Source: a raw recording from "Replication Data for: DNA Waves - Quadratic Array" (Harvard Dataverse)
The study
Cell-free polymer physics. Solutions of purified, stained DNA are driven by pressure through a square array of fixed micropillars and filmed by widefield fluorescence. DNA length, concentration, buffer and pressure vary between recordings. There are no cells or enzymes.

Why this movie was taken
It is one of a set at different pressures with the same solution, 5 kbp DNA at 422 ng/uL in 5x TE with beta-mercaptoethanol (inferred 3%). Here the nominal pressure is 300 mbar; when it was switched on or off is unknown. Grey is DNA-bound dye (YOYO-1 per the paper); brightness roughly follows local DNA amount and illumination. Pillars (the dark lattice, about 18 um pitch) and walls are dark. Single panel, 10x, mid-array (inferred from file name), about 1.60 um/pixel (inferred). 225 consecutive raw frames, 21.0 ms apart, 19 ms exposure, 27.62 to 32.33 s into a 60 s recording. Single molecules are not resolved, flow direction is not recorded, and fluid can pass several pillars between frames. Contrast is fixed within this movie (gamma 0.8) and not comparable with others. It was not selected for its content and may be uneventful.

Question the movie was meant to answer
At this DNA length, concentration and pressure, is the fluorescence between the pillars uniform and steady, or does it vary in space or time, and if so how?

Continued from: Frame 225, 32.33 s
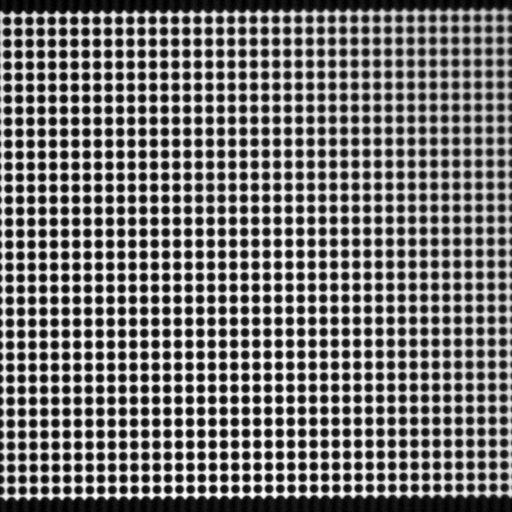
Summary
This cell-free system is a fairly concentrated solution of short DNA flowing through a pillar array. Each 5 kbp molecule is a coil a few tenths of a micrometre across, far smaller than the gaps, and at 422 ng/µL neighbouring coils are probably only near overlap and barely entangled. Flow should stretch coils between pillars while thermal motion recoils them. In other work, lambda DNA, about ten times longer, forms large regular waves in such arrays at high flow speed (PMC10893274).

No such gathering appeared from 27.62 to 32.33 s. YOYO-1 fluorescence kept its level to within about 0.1 percent and its repeating pattern around the pillars, up to both side walls. The solution was moving throughout: a faint unevenness, about 0.1 percent, drifted from the dimmer to the brighter side at two to three pillar spacings per frame, a little over 2 mm/s, with the fastest fluid two to three times faster. One small bright clump also crossed the array along a single lane between 29.97 and 31.55 s at about 0.5 mm/s. The fixed dimming toward one side is probably illumination or focus; it lies upstream, so bleaching along the flow does not explain it. These short chains probably hold too little elastic stress to amplify unevenness, but their stretch is not visible.

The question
DNA fluorescence between the pillars is uniform and steady, apart from the fixed side-to-side dimming, one passing clump and a few fixed specks. The frames at 27.62, 28.94, 30.21, 31.09 and 32.33 s show the same pattern without bands, waves or depleted lanes, and the consecutive frames around 30.12–30.35 s argue against fast, broad waves being missed between frames.

The movie answers clearly for large-scale concentration patterns during these 4.7 s: a travelling band pattern 150–300 µm long carried with the bulk flow should have been measurable even at 0.1 percent. It answers only partly for the condition as a whole: clumps smeared within one 19 ms exposure, depth-averaged variations, and rarer events could escape. It shows that fluid was moving steadily along the channel, but not that streamlines around each pillar were smooth.

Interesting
First, a bright clump, a few micrometres across at most, enters from upstream, covers the first few pillars at about 0.8 mm/s, slows to about 0.5 mm/s and leaves downstream without tail or lane change. I am confident that it moved with the flow, but not whether it is DNA, dye or debris, nor why it is several times slower than the bulk; a path near the floor or roof is my guess. Refocusing through the depth while following such clumps would test this.

Second, a tiny bright speck stays lodged in one gap throughout, clear at 28.94, 29.93, 30.21 and 32.33 s, with a dim patch just upstream. A similar object sits slightly shifted at the same place in the 400 and 500 mbar recordings and is not seen at 50 or 2000 mbar, so it is probably a trapped particle rather than a camera fault. Rinsing with dye-free buffer, then adding DNase, would test whether it contains DNA.

Third, the pillars gain no bright rims or tails and the DNA does not fade. Short coils probably slip past without accumulating, and flow renews most of the DNA in view about every third of a second. Confidence is moderate, because thin or pre-existing adsorbed layers would be hidden. Comparing fading and rims with pressure on and off, with 5 kbp and longer DNA, would test this.

